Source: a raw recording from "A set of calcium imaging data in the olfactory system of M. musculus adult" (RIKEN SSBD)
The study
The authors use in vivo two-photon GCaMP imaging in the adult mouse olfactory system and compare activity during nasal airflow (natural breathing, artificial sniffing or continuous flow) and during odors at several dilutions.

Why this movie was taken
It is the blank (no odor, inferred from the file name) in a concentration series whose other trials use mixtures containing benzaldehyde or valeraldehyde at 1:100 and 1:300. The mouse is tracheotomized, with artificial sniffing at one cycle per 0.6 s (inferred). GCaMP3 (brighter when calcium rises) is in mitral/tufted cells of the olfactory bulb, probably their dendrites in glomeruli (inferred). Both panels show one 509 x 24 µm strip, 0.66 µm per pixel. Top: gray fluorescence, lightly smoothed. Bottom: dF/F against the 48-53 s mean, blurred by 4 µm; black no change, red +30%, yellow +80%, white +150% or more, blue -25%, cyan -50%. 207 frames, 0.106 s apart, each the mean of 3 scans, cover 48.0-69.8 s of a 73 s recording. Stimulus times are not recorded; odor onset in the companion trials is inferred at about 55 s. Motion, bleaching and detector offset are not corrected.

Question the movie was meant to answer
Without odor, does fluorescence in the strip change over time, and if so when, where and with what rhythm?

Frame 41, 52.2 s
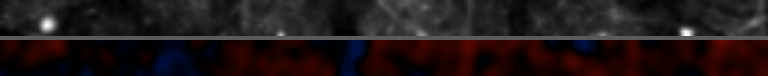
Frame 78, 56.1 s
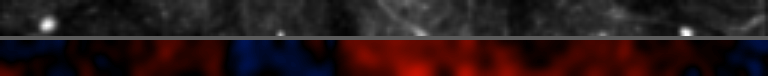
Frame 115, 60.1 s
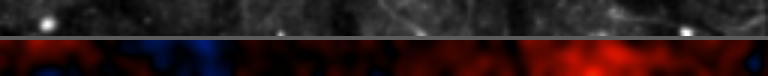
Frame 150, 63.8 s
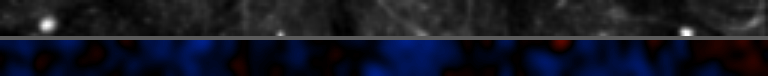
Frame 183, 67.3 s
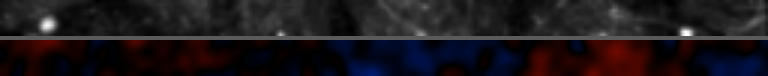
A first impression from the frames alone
Blank trial contains a strong response in two neighbouring glomeruli with a sharp start and end. Seen: against a weak sniff rhythm, the middle neuropil jumps to about +46% at 55.7-55.8 s (notes). Its neighbour then builds to about +46% at 57.1 s, and both fall to baseline by 62.2 s. Last pulses are still about +14 to +17% at 61.8 s, so the end is a step rather than the tail of a decay. The period matches the companions' inferred stimulus window, yet per the notes the patches that respond most strongly there stay silent. Inference: a valve-linked flow or pressure change, or a trace contaminant that recruits a different set of glomeruli. Either would mean the blank is not a pure airflow baseline.

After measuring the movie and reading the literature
"Blank" trial carries a weak, stimulus-timed response
In the one trial labelled as having no odor, several areas of the mouse smell centre became active for about six seconds at nearly the same time as in four odor trials, so the "blank" delivery was probably not neutral, perhaps because it carried a faint smell.

What cannot be tested comes first. Only one blank is available, from one mouse, with no valve, flow or odor record. Its cause is therefore inferred.

The episode itself is seen clearly in 1 of 1 blank. Against a steady 0.60 s sniff rhythm, the middle glomerular area jumps within one frame, from about +5% to about +55% at 55.62 s, and reaches +86% at 55.73 s. Its right-hand neighbour grows over three sniffs to +99% at 57.1 s and then adapts. The remaining elevation ends near 62 s. Six of nine regions rise with this window, so it is not confined to two glomeruli; two are silent and one rises without a clear end. The separately processed colour panel and a different baseline give the same result, so projection, averaging or display did not produce it.

Timing is the strongest clue. In four of four odor trials from the same strip, responses begin at 55.1-55.4 s and the pooled largest fall is at 61.97-62.29 s, against 62.29 s in the blank. One region, the neighbour in one benzaldehyde trial, falls earlier, at 60.06 s. Spontaneous events occur before odor in three of four odor trials, and one has a step of +1.96 against +3.57 here, but none of five pre-stimulus periods shows an equally large, long and aligned episode. A link to stimulus delivery is therefore likely.

Whether that link is chemical or mechanical is much less certain. The neighbour's build-up and adaptation, and the unchanged sniff phase, suggest a weak odor. Two tests that seemed to support this did not hold. Spontaneous maps resemble the late odor maps nearly as well as the blank does (up to 0.79 against 0.58-0.82), and the benzaldehyde match is no better than chance once the silent areas are left out. Sniff pulse size also rises in a silent area as much as in the middle area. A flow or pressure change therefore stays a serious rival.

The claim of a different set of glomeruli needs narrowing. The prompt odor responders are silent, but the two main active areas are among the strongest sustained responders, the neighbour reaching about 250-330% with odor. Carry-over of the full mixture should have recruited the silent areas; solvent vapour, line background or a partial contaminant fits better.

The source paper, probably Iwata and colleagues 2017, could not be read. The nearest paper opened, PMC7378796, flushes its lines against contamination and matches flow against tactile effects, so both hazards are known. What remains is a caution: in this one blank, 55-62 s should not be taken as an airflow-only baseline.

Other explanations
1. Valve-linked flow or pressure change on mechanosensitive neurons (about 20%, raised from 15%). For: exact window; abrupt one-sniff M burst. Pulse size does not exclude it: during/before ratios are N 1.71, L0 1.45, M 1.22, M2 1.27 in responders, but silent A also rises 1.27 (z 1.6), R 1.16 (z 2.0), B falls to 0.77 and responder L25 to 0.79. Against: unchanged period and phase; N raised for six seconds.
2. Spontaneous activity (about 8%, raised from 3%). For: M or N exceeds 3 SD before odor in 3 of 4 odor trials, up to about 40%; Bz100 M has a 2-s mean of 23% against 29% here; spontaneous maps resemble the odor maps. Against: N's highest 2-s pre-stimulus mean is 11% against 64%; both edges match the stimulus window.
3. Carry-over of the same full mixture (about 10%, counted within the 65%). Against: A exceeds 190% and B 100% on the first odor sniff in 4 of 4 trials, yet both are silent here. The file number hints that the blank came first; order is unknown.
4. Mislabelled trial or a much more dilute step (about 5%). Against: far weaker than at 1:300 (N peak 99 against 255%; A 26 against 278-329%).
5. Motion, focus or display artefact (under 2%): stable position, silent neighbours, same jump in the second panel. Static spots rise 2-8% in the window, possibly from surrounding tissue.

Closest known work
Nearest opened: PMC7378796 (passages). Lines were flushed with clean air between odor trials to minimise contamination, and exchange-air flow was matched to minimise the tactile component. Same: names both main explanations as known hazards. Differs: no blank response like this in the passages read. What is left as new is only a dataset-specific warning about this one blank.
PMC9352350 (passages): blank and solvent controls; parts washed to limit odorant adsorption and inter-trial contamination. Differs: sensory input imaging, no such episode in the passages read.
PMC3027679 (passages): rat bulb with deodorized air at different flow rates; slow LFP unaffected, some M/T cells' spontaneous activity changed. Differs: electrophysiology, steady flow.
PMC13116878 (passages): airflow contributes to glomerulus-specific basal activity; cites airflow responses in many glomeruli. Differs: awake basal map, no stimulus-locked blank.
PMC6397951 (passages): aldehydes in mineral oil, glomerulus-specific onset latencies; no blank result found in the passages.
PMC7335155 (abstract only): antagonism in odor mixtures; unrelated to blanks.

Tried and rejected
Motion: rejected. Display or baseline effect: rejected, same result in the second panel and with a late baseline. Whole-strip brightness change: A and B flat. Change of sniff period or phase in M or N: none found.
Withdrawn: pulse size as evidence against a flow change, because silent A grows as much as responding M, and L25 shrinks. Weakened: map correlation as evidence for odor, because spontaneous maps correlate nearly as well.
Not supported as stated: a "different set" of glomeruli, since M and N are among the strongest sustained odor responders; yet the prompt responders A and B are indeed silent.
Timing exceptions: N in Bz300 falls most at 60.06 s and R in the blank does not stay down after its pulse at 61.76 s.
Searches for published odor-like blank responses gave no direct match.

